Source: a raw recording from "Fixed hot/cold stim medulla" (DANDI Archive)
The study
The authors image live larval zebrafish while the water flowing past them is warmed and cooled, to ask how medulla neurons represent hot and cold.

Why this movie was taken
It is one of many recordings; optical planes were recorded one after another, each during its own run of the temperature sequence. Nobody chose it for what it shows, so it may be uneventful. Fish 89, 7 days old, nac -/-; Elavl3-H2B:GCaMP6s; plane index 9, aimed at the medulla, though neighbouring regions may be included. Each small spot is a neuronal nucleus, brighter when its neuron is active. One grey panel, 171 frames, 0-1068 s, each a 6.3 s average of 15 raw frames, so faster changes are blurred; 0.893 µm per pixel. Fixed contrast, gamma 0.75, slight smoothing; no motion or bleaching correction. Speckle is photon noise; focus may drift; the picture may be rotated or mirrored. Approximate temperatures: 24.8 °C at start, 18.3 at 76 s, 25.6 at 101 s, 24.2 at 134 s, 31.5 at 159 s, 28.8 at 193 s, 34.8 at 220 s, near 32.5 at 248-318 s, 18 at 410-495 s, 25.4 at 538-625 s, 33.2 at 663 s, 32.0 at 742 s, 25.4 at 804 s, 18 at 919-969 s, 29.9 at 1017 s, 25.3 at 1049 s, 31.3 at end.

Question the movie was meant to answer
Does the brightness of nuclei in this plane change with water temperature, and if so where and when?

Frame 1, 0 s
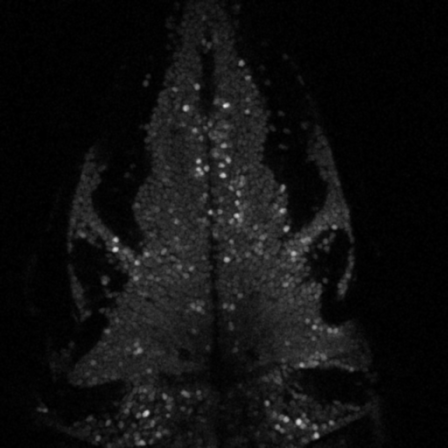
This is the hindbrain of a 7-day-old zebrafish, with neurons packed on both sides of a dark midline. The narrowing end is probably the caudal medulla, running toward the spinal cord. The broad end would then be rostral hindbrain, and the separate field of nuclei beyond the dark gap may be cerebellum or midbrain. Two dark zones along each side hold only scattered nuclei and are enclosed by strips of neurons; they are probably lateral neuropil, where axons and dendrites meet and a nuclear indicator leaves little to see.

In larval zebrafish, other work shows that trigeminal sensory neurons detect warming and carry the signal into the hindbrain. Circuits there transform it into responses to temperature level or change and pass it to premotor neurons that control swimming. Cooling is less well understood. When a neuron fires, calcium enters the cell and spreads to the nucleus, where H2B-tethered GCaMP6s brightens and then fades over seconds, so each spot gives a slow readout of recent spiking.

The water is now about 24.8 °C, before the first cooling. Most neurons sit at a dim, even baseline, while a scattered minority are bright, notably beside the midline in the medulla, along its lateral edge and in the rostral field. These cells may be spontaneously active, or may simply express more indicator; one frame cannot separate the two. Temperature coding would show as brightness that repeatedly follows cooling or warming, ideally in matching groups on both sides.

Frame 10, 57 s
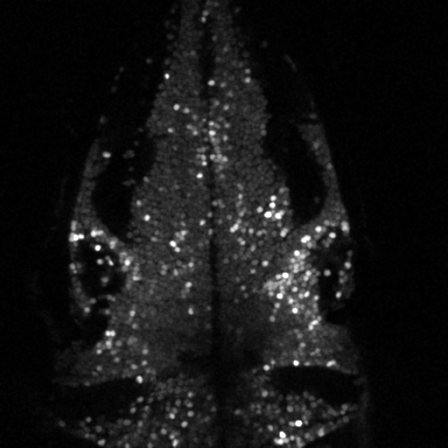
Neurons in the lateral, more rostral hindbrain are being recruited progressively, and this is the first candidate cooling response. On one side, a dense patch bordering the more rostral lateral neuropil is dim at 19 s, begins to brighten at about 25 s, and by 50-57 s holds dozens of strongly bright nuclei. The opposite side joins more weakly, mostly around its own lateral neuropil and further rostrally. The plane may be tilted, so it could sample different cells on the two sides.

The slow climb fits neurons that keep firing as the water cools toward 18.3 °C at 76 s, with calcium and slow nuclear GCaMP6s accumulating together. Arousal, swimming effort or spontaneous activity could look the same, so repetition at later coolings is the test.

A small lateral medulla cluster is already bright by 13 s and persists, so it probably did not start with this recruitment. Different nuclei appear between 0 and 13 s because the focus shifted, so comparisons are safer from 13 s on.

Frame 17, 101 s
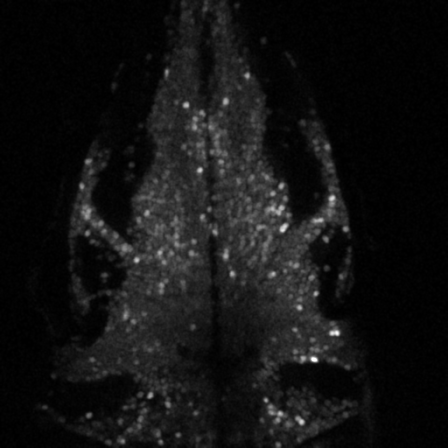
The candidate cooling response peaks at the cold extreme and collapses as the water rewarms. From 57 to 75 s, recruitment spreads from the lateral patch into more medial hindbrain neurons on both sides, the midline medulla and the rostral field, levelling off at about 69-75 s, near the 18.3 °C minimum. By 88 s most of the patch has dimmed, and by 94 s only scattered nuclei stay bright. This fits neurons driven by cold or falling temperature that stop firing when warming begins, leaving nuclear calcium to decay over seconds. A swim or arousal state ending would look similar.

Some of the loss may be a focus shift, since partly different nuclei appear after 75 s. However, the lateral medulla cluster stays bright through 94 s, which argues against uniform dimming.

At 101 s, hindbrain nuclei are smeared, probably because the fish or tissue moved during averaging. The diffuse brightening across the mid-hindbrain could be early warming activity, but it needs a sharp frame to confirm.

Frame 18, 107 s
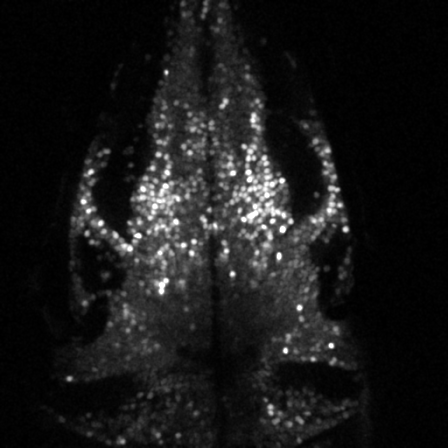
A large population of hindbrain neurons has switched on, nearly symmetrically, at the end of the first rewarming. Within one 6 s frame, dozens of strongly bright nuclei fill the lateral medulla on both sides, with bands running caudally along its edges, weaker midline groups, and more activity in the strips of cells outside the lateral neuropil. The more rostral hindbrain stays mostly dim and the far rostral field fades slightly, so this is not a global brightness change. This sharp frame supports activity behind the earlier diffuse brightening, although smearing had probably hidden some of it.

The onset is much faster than the climb during cooling and more bilateral, fitting neurons driven by the roughly 7 °C warming. However, it follows the probable movement at 101 s, so swim commands, sensory feedback or arousal could contribute, and a focus shift may have exposed other cells. Repetition near 159 s would favour warming.

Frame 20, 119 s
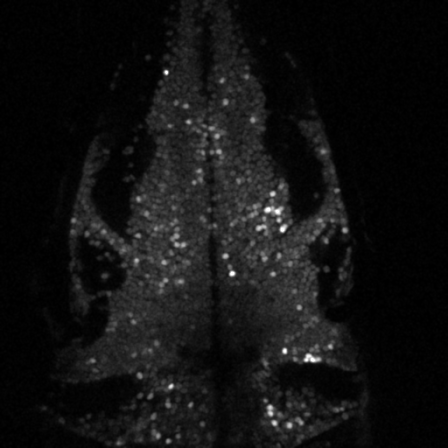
The warming-associated population shuts off almost as fast as it came on, which points to a brief burst rather than sustained coding of warmth. Both lateral medulla groups and the strips outside the lateral neuropil dim together by 113 s and are near baseline at 119 s, while the water stays close to 25 °C. Most of these neurons had probably stopped firing by about 107 s, leaving calcium to clear and nuclear GCaMP6s to fade. They may adapt quickly or respond to the rate of warming, but a swim or startle burst around the movement at 101 s fits equally well.

Dim, packed nuclei remain resolved at 119 s, so defocus alone does not explain the loss, although a small depth change could swap some cells. The lateral medulla cluster on one side stays bright, consistent with its earlier persistence. A few nuclei beside the rostral gap and in the field beyond it brighten by 119 s, too few and too late to assign to temperature.

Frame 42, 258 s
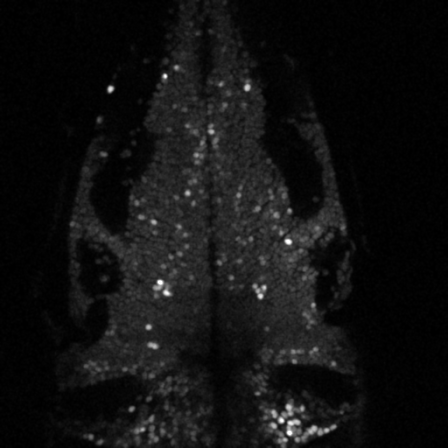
The broad burst seen at 107 s does not recur at either of the next two warmings, which weakens a simple warming account and favours a swim or arousal burst. At 163 s, just after the water reaches 31.5 °C, only scattered lateral medulla neurons are bright, and no large bilateral group appears at any point up to 258 s, including the 34.8 °C peak.

Two smaller heat candidates emerge instead. At 214-226 s a few neurons flare where one lateral strip joins the hindbrain, and they fade by 245 s, so they may signal the hottest water or its approach. Compact clusters at mirror positions in the more rostral hindbrain are bright together by 232 s and stronger at 258 s, near 32.5 °C. They were dim at 188 s, at 29 °C, with the tissue in almost the same position, so a focus change is an unlikely cause and sustained heat a better one.

On one side, far rostral neurons are dim at 163 and 214 s but bright at 188, 232 and 258 s. The tissue slides 2-3 µm along the body axis with each warming and then returns, so an accompanying depth shift could hide these neurons as easily as warming could suppress them. The lateral medulla cluster fades by 258 s, so its activity, or its place in focus, was not permanent.

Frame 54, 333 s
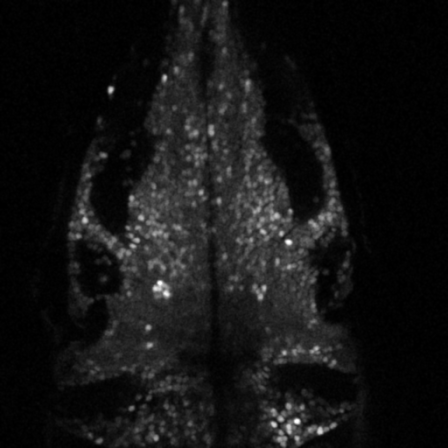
The broad bilateral burst returns, this time probably as the water starts to cool rather than warm, so a swim or arousal event now explains it better than warming. Through the steady period near 32.5 °C, up to 320 s, only a sparse set of neurons is bright, with a few flaring individually. By 333 s many lateral medulla neurons on both sides brighten together, along with the strips outside the lateral neuropil, much as at 107 s. Nuclei are also streaked along the body axis, suggesting the fish moved while the population fired. Swim commands, sensory feedback or a startle to the temperature change are all possible; smearing makes individual cells hard to match.

The mirror rostral clusters stay bright throughout the steady heat, which fits sustained heat coding but also tonic activity unrelated to temperature. The one-sided far rostral group also persists through 320 s while the tissue hardly moves, so heat itself does not suppress it. The coming cold hold will test both groups.

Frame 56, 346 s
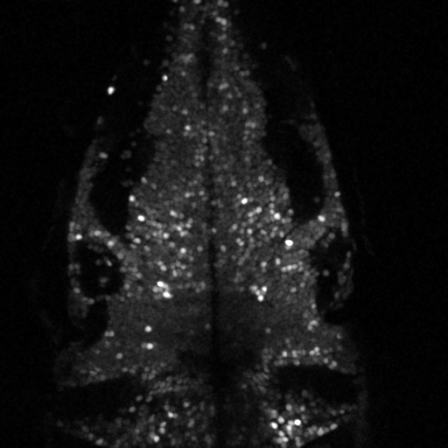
The burst reaches its height and then largely ends, behaving like the one at 107 s: a brief, bilateral volley rather than the slow build-up seen during the first cooling. At 339 s, now in a sharp frame, dozens of lateral medulla neurons are strongly bright on both sides, with the strips outside the lateral neuropil and several bright cells near the midline. By 346 s most have dimmed, so their firing probably stopped within seconds, leaving nuclear calcium to decay. This repeat after probable movement strengthens the swim or arousal account, though the start of cooling may have provoked it.

A scattered bilateral set stays bright at 346 s. These neurons may be fading slowly, still firing, or beginning to respond to cooling; some bright cells differ from those at 339 s, so a small depth shift may contribute.

The mirror rostral clusters and the one-sided far rostral group remain bright throughout, so neither simply follows the burst.

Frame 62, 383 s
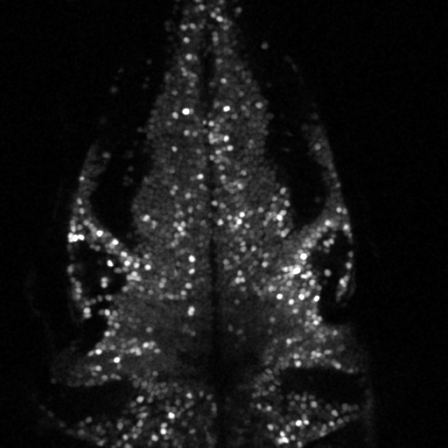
The candidate cooling response has returned, which makes cold or falling temperature a stronger explanation for it. The lateral, more rostral hindbrain is only modestly active at 358 s, then climbs through 364-383 s as the water cools toward 18 °C. The dense patch beside one side's lateral neuropil is again strongest, while the other side responds mainly around its own neuropil and further rostrally. Scattered midline and caudal medulla neurons join, as before. This slow recruitment contrasts with the abrupt volleys and fits sustained firing accumulating nuclear calcium, although arousal during cooling remains possible.

The mirror rostral clusters do the opposite: bright through 358 s, they fade over 364-383 s on both sides. Neurons driven by heat would fall silent this way, so the heat-coding reading gains support.

Different nuclei appear at about 364 s, suggesting a small depth shift. However, the opposite trends continue afterwards in a fairly stable view, so that shift alone does not explain them.

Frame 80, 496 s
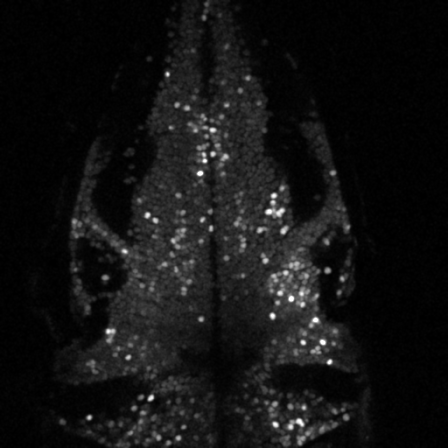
The cold response peaks as the water reaches 18 °C, then mostly adapts during the hold. Neurons around the lateral neuropil on both sides, across the mid-hindbrain and in the medulla brighten further from 383 to 402-421 s, then dim by 440-459 s and more slowly to 496 s, although the water stays cold. Most therefore probably signal cooling or a recent change, with firing falling through adaptation or inhibition; waning arousal would look similar. Dim nuclei stay resolved throughout, so defocus is an unlikely cause.

A smaller set persists, which fits coding of cold itself: part of the dense patch beside one side's neuropil, midline medulla neurons and a lateral medulla cluster on the patch's side. The strips bordering the neuropil fall nearly to baseline, so neighbouring populations separate into transient and sustained types. If that cluster is the one bright at the start and faded in the heat, it may track cooler temperatures rather than being simply tonic. Rewarming will test this.

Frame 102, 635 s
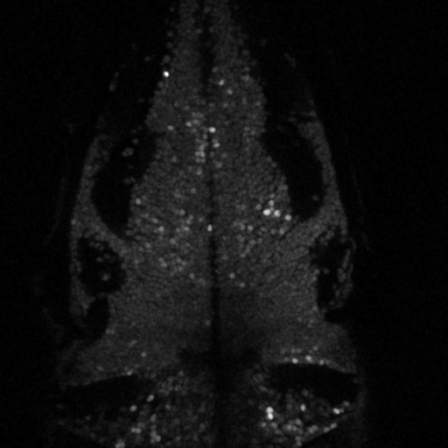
Rewarming silences the cold-sustained patch, the clearest evidence yet that these neurons are driven by cold. Dozens of its nuclei are bright at 496 s, only a few at 521 s as the water warms, and almost none by 540 s at about 25 °C. Resolved dim nuclei remain in the patch, so its neurons have probably stopped firing, or been inhibited, and cleared their calcium. The tissue shifts a few micrometres while warming, but the patch is still quiet at 578-609 s, when the tissue has returned, so displacement does not explain the loss and mild warmth does not hold these neurons active.

Midline medulla neurons dim more gradually. The lateral medulla cluster weakens by 540 s but never goes silent, and a few cells are brighter again by 609-635 s. It therefore does not simply track cold; it may be partly tonic, and small depth changes could alter which cells are seen.

No broad volley accompanies this rewarming, further weakening warming as its cause. The mirror rostral clusters show no strong return at 25 °C, nor at 635 s as warming begins, consistent with needing greater heat. The one-sided far rostral group is still bright at 515-521 s but dims sharply by 540 s, and only a few of its neurons recover at 25 °C, fewer than in the steady heat.

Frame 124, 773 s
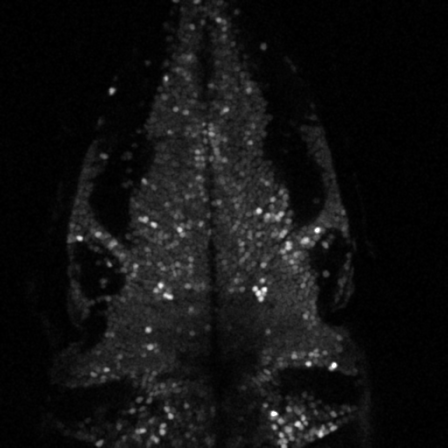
Heat brings back the mirror rostral clusters, strengthening the case that they carry a sustained heat signal. They are absent at 635 s, both are visible by about 697-704 s, and both strengthen through 729-748 s near 32 °C. They are still bright at 773 s as the water cools, as at 358 s. At 678 s the water is already 33 °C and the tissue has returned from its warming shift, yet the clusters are still dim, so the delay suggests slow integration of heat rather than focus alone.

The neurons where one lateral strip joins the hindbrain brighten again as the heat peaks, at 653-666 s, and then partly weaken, as at 214-226 s. Midline medulla pairs follow a similar course at 660-678 s. Both are possible transient warming responses.

Weak bilateral volleys light lateral medulla neurons for about one frame at 710 s, in steady heat, and more strongly, with the strips, at 748 s, as cooling from heat begins. Both come with signs of movement, so a swim or struggle explains them better than any particular temperature change.

The one-sided far rostral group is weaker at 653-660 s, while the tissue is displaced, and strong by 697-704 s with the water still near 33 °C. Heat therefore does not suppress it, and the dip is probably at least partly a depth shift.

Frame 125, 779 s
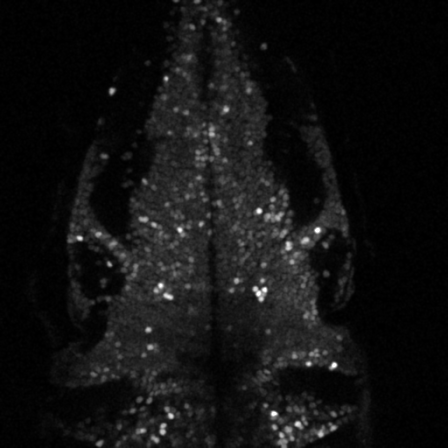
The mirror rostral clusters stay strongly bright on both sides although the water has probably already fallen to about 28 °C, midway in its drop from 32 to 25.4 °C. Either these neurons are still firing at this intermediate warmth, or their firing has stopped and nuclear calcium is clearing slowly; at 358 s they likewise outlasted the start of cooling. How far they fade once the water settles near 25 °C will help separate the two.

The lateral medulla neurons and the strips outside the lateral neuropil hardly change from 773 s, with several still bright. The 748 s volley had largely ended by 754 s, so these cells probably show ongoing sparse activity rather than its slow tail. The broad cold-response population shows no clear recruitment yet, so this moderate cooling from heat has not visibly engaged it. Two nuclei medial to one mirror cluster look brighter, but a small depth shift could explain so few cells.

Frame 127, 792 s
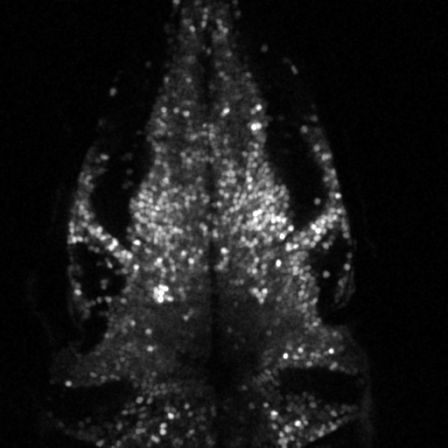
A broad bilateral volley fires again, this time well into the cooling, at roughly 27 °C. Lateral medulla neurons on both sides and the strips outside the lateral neuropil brighten within one 6 s frame at 785 s. By 792 s they are stronger still, with well over a hundred sharply resolved nuclei lit. Medial rostral hindbrain stays dim and the far rostral field barely changes, so this is selective recruitment.

Nuclei are streaked along the body axis at 785 s, as around the volleys at 101-107 and 333-339 s. This further pairing with probable movement favours swimming or struggling, through motor commands, sensory feedback or arousal. Cooling may have provoked it, but it comes about 40 s after the water began to cool, so the turn itself is not the trigger.

The mirror rostral clusters persist, one gaining bright cells while the other dims slightly. That opposite change could reflect a small depth shift, so it says little about heat coding.

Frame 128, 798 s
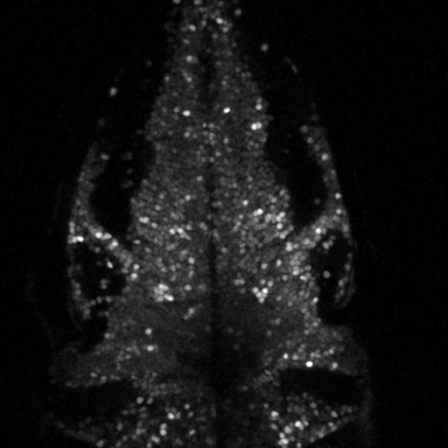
The volley collapses within one frame, so this population probably fired only briefly around 785-792 s and stopped, leaving calcium to clear. Most lateral medulla neurons on both sides fall back toward baseline by 798 s. Scattered bright cells remain, more of them on the side that was stronger at 792 s. The strips outside the lateral neuropil fade less, perhaps because their neurons fire longer or clear calcium more slowly. This brief time course, as at 107-119 and 339-346 s, suits a swim or struggle better than coding of the water's steady slide toward 25.4 °C.

Packed dim nuclei are well resolved, so defocus does not explain the loss. However, several bright nuclei differ from those at 792 s, so a depth shift has probably exaggerated its speed.

The mirror rostral clusters remain visible at about 26 °C, one dimmer and the other little changed. With the probable depth shift, this is not yet clear evidence of heat-driven activity ending. The far rostral field is largely unchanged.

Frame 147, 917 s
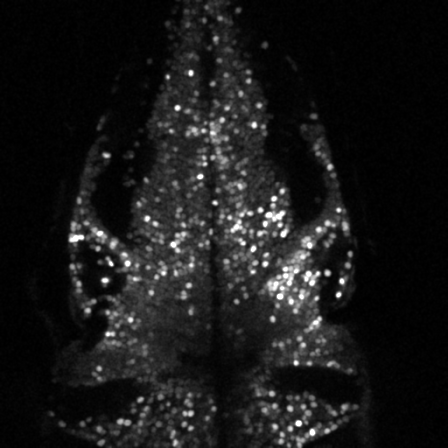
The broad cold response is recruited a third time as the water falls toward 18 °C, which makes cooling a much better explanation than chance arousal. The hindbrain first quiets to near baseline by 854 s. A lateral medulla cluster strengthens from 836 s, the dense patch beside the lateral neuropil on the same side from 854 to 880 s, and midline medulla and opposite-side neurons join mainly at 898-917 s. This spread may reflect neurons with different cold thresholds, or recruitment through local circuits, but the exact temperature at each step is uncertain. Many nuclei can be followed in place while they brighten, so a focus shift cannot explain the climb. The early rise also suggests that the lateral medulla cluster has a real cold component, despite its earlier tonic activity.

The mirror rostral clusters shrink at 817 s, are essentially gone by 854 s and stay silent in the cold. Their persistence after 773 s was therefore probably lingering activity or slow calcium decay, consistent with heat coding. The rostral field gains bright nuclei by 917 s, perhaps joining the cold response.

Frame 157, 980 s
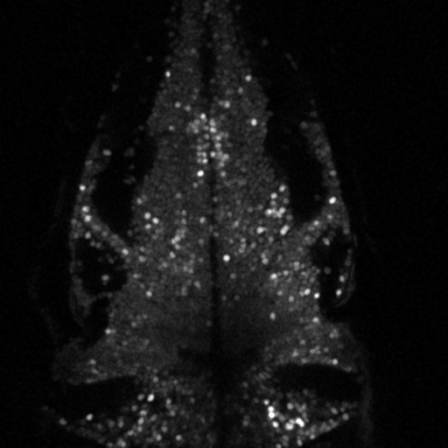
The cold response peaks, partly adapts during the 18 °C hold, and then collapses as rewarming starts, much as in the previous cold hold. Neurons of the dense patch are strongest at 917-936 s. By 949-967 s the strips bordering the lateral neuropil and much of the patch have dimmed, while part of the patch, the lateral medulla cluster and midline medulla pairs stay active.

From 967 to 980 s the patch and most mid-hindbrain neurons drop sharply, although the water has warmed only about 2 °C. The tissue moves less than a micrometre in this time, so displacement is not the main cause. Because nuclear calcium clears slowly, their firing probably fell almost as soon as warming began. This suggests sensitivity to the direction of change, or possibly inhibition by warming, rather than a simple readout of cold.

Midline medulla neurons outlast the patch, so they may fire longer or clear calcium more slowly. In the one-sided far rostral group, the brightest neurons of the late hold remain bright at 980 s while others around them fade, so these few do not share the rapid silencing.

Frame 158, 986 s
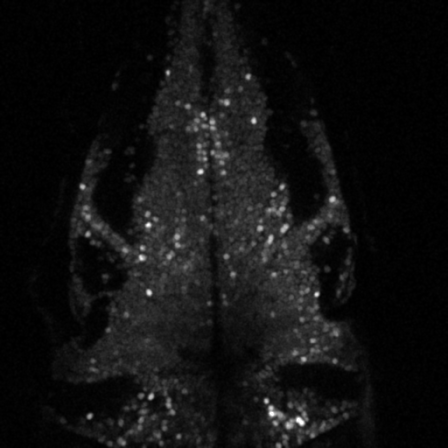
The cold-driven neurons keep quieting as the water rewarms to roughly 22 °C. The dense patch beside the lateral neuropil loses most of its remaining bright nuclei, and neurons in the mid-hindbrain on both sides fade a little further. The patch's signal above baseline has roughly halved in each of the last two 6 s frames, a steady proportional decay expected if most firing has already stopped and leftover nuclear calcium is clearing, although the tissue has now shifted by about a micrometre and may add to the loss.

The lateral medulla cluster on the patch's side also dims but stays visible, and the midline medulla pairs weaken only slightly. Both again outlast the patch, as they did in the previous rewarming, so slower shutdown seems to be a reproducible property of these groups.

A few nuclei brighten near the opposite neuropil and beside the lateral medulla cluster, while others vanish nearby. This mixed exchange points to a small depth shift rather than early warming responses. No broad volley or mirror rostral cluster activity appears, and the one-sided far rostral group stays bright despite warming.

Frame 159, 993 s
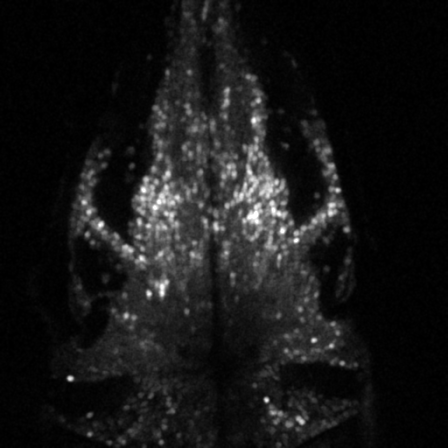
A broad bilateral volley fires again, this time during rewarming at roughly 25 °C. Within one 6 s frame, around a hundred lateral medulla neurons brighten across the two sides, with the strips outside the lateral neuropil and cells running caudally along the medulla's edges. More rostral hindbrain stays mostly dim, so recruitment is again selective. Many nuclei are elongated along the body axis, suggesting movement, and this again fits swimming or struggling through motor commands, sensory feedback or arousal.

Like the 107 s volley, it accompanies warming from 18 °C, here the steepest of the sequence, about 10 °C in 26 s. In three other planes of this fish, each imaged during its own run, a bilateral burst comes within about one frame of the same point. Fast warming therefore probably provoked this event, whereas earlier volleys came with cooling or steady heat, so temperature is unlikely to be the only trigger.

The one-sided far rostral group dims and the midline medulla pairs lose their distinct pattern. Inhibition during warming or movement is possible, but different nuclei are visible, so a depth shift probably contributes. A small cluster brightening in one side's rostral hindbrain could be an early heat response; persistence and a mirror partner would support that.

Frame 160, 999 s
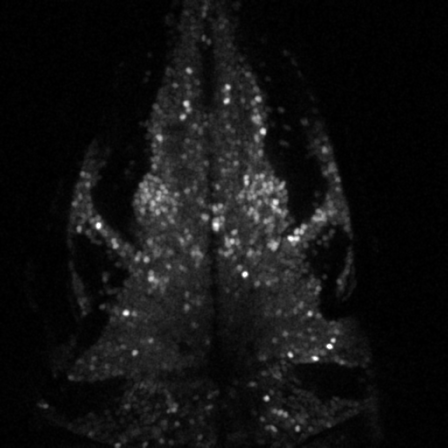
The volley is already subsiding while the water keeps warming, now roughly 27 °C, so these neurons are not simply following temperature upward. Most cells in the bands along the medulla's edges and in the strips outside the lateral neuropil have dimmed, probably because firing stopped within seconds and nuclear calcium is clearing. Two compact lateral medulla groups, one on each side, remain moderately bright. Their neurons may have fired longer, may clear calcium more slowly, or may be starting to respond to warmth.

A small midline group level with these clusters is brighter, as are paired cells flanking the midline further caudally. They could be responding to warming, as suggested at 660-678 s, but nuclei are now round and many differ from 993 s, so the tissue has probably settled at a slightly different depth.

The small rostral cluster seen at 993 s has faded without a mirror partner, which argues against an early heat response. The one-sided far rostral group stays dim.

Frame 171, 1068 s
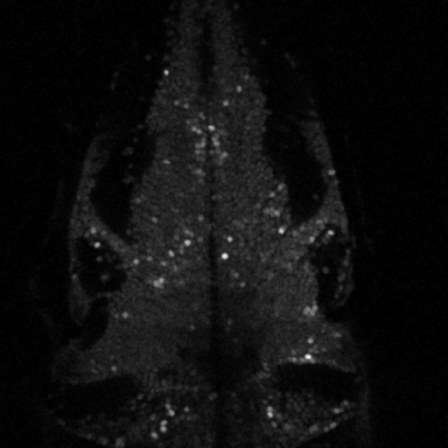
The hindbrain returns to a sparse resting state although the water rises to about 30 °C, falls to 25.3 °C and warms again to about 31 °C. The volley is over by 1005 s: one compact lateral medulla group is dark, and the dozen or so cells still bright on the other side lie where the long-active lateral medulla cluster sits, so they are probably its tonic members rather than a volley tail. They thin to a few by 1024-1030 s. No new volley appears, so temperature change alone does not reliably trigger one.

The midline medulla pairs reappear by 1011 s and persist through both swings. Their loss at 993 s was therefore probably a depth shift rather than inhibition, and part of their activity seems tonic.

The cold-response population stays quiet during the fall to 25 °C, suggesting it needs colder water or larger drops. Small rostral clusters on both sides at 1043 s weaken by 1055 s amid a depth change, and the mirror clusters stay dim, so brief warmth evokes no convincing sustained heat response. The far rostral group is strongest at 1024-1030 s and weaker at 1005 and 1068 s, when the tissue is displaced, so its dips may be depth shifts and give no good evidence of suppression by warming.

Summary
Neurons in this larval hindbrain probably receive temperature signals relayed from sensory neurons, and slow nuclear GCaMP6s reports their recent firing. Three activity patterns emerged.

A broad cold-responsive population climbed over tens of seconds during all three coolings to about 18 °C, peaking near 69-75, 402-421 and 917-936 s. It was strongest in a dense lateral patch on one side. During the two cold holds many cells dimmed while a subset persisted, and each rewarming quietened most of the population (75-94, 496-540 and 967-986 s).

Compact mirror-position clusters in the rostral hindbrain were active in sustained heat (about 232-358 and 697-798 s) and faded as the water cooled. A few neurons at the base of one lateral strip flared as heat peaked, at 214-226 and 653-666 s.

Brief bilateral volleys swept the lateral medulla and the strips outside the lateral neuropil at 107, 333-339, 785-792 and 993 s, with weaker events at 710 and 748 s. Most accompanied probable movement, suggesting swimming or struggling. Between events, activity was sparse, as at 635 and 1068 s.

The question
The movie largely answers it: yes, many nuclei change with temperature. Cold is the clearest case. The lateral patch, mid-hindbrain and midline medulla brighten at each cooling to 18 °C, as at 917 s, and most are quiet at 635 and 1068 s. Cold and falling temperature both seem to contribute, since some cells adapt and others persist.

The tissue slides a few micrometres whenever the water warms or cools, probably with a change of depth, so only comparisons at matched position are safe. At matched position, the patch cells are about four times brighter at 18 °C than at 25 °C, and the mirror clusters about three times brighter near 32.5 °C than at 25 °C. Brief warmth near 1017 s evoked no convincing cluster response. A one-sided far rostral group is brighter in both steady heat and cold than at 25 °C, and its dips during warming follow the displacement, so they do not show suppression.

Most volleys are not tied to temperature: they came during warming, cooling and steady heat. Unmeasured behaviour and a single main plane limit certainty.

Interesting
1. Cold-driven neurons may be switched off by the direction of change. The patch lost much of its signal between 967 and 980 s, after only about 2 °C of rewarming and little tissue movement. Loss of falling-temperature drive or inhibition from warming-sensitive neurons could explain it. Confidence is moderate, since loss of cold drive would look similar. Test: rewarm in small steps from several cold levels, with inhibition blocked or warming-sensitive neurons silenced.

2. Transient and sustained cold cells may be separate classes. Strips bordering the lateral neuropil adapted, while midline pairs, part of the patch and the lateral medulla cluster lasted longer. They may encode temperature change and level respectively. Confidence is moderate, because arousal could wane too. Test: vary cooling rate and hold length, track the same cells in volumes, and identify their transmitters.

3. Fast warming may trigger a motor volley. The 993 s volley, during the steepest warming, has a counterpart within about one frame in three other planes of this fish, whereas the bursts at 107, 333-339 and 785-792 s do not; another fish checked shows none there. Confidence is moderate. Test: track the tail while varying warming rate and start temperature.

The one-sidedness of the cold patch is probably a sampling effect of a tilted plane: two deeper planes of this fish respond about equally on both sides.

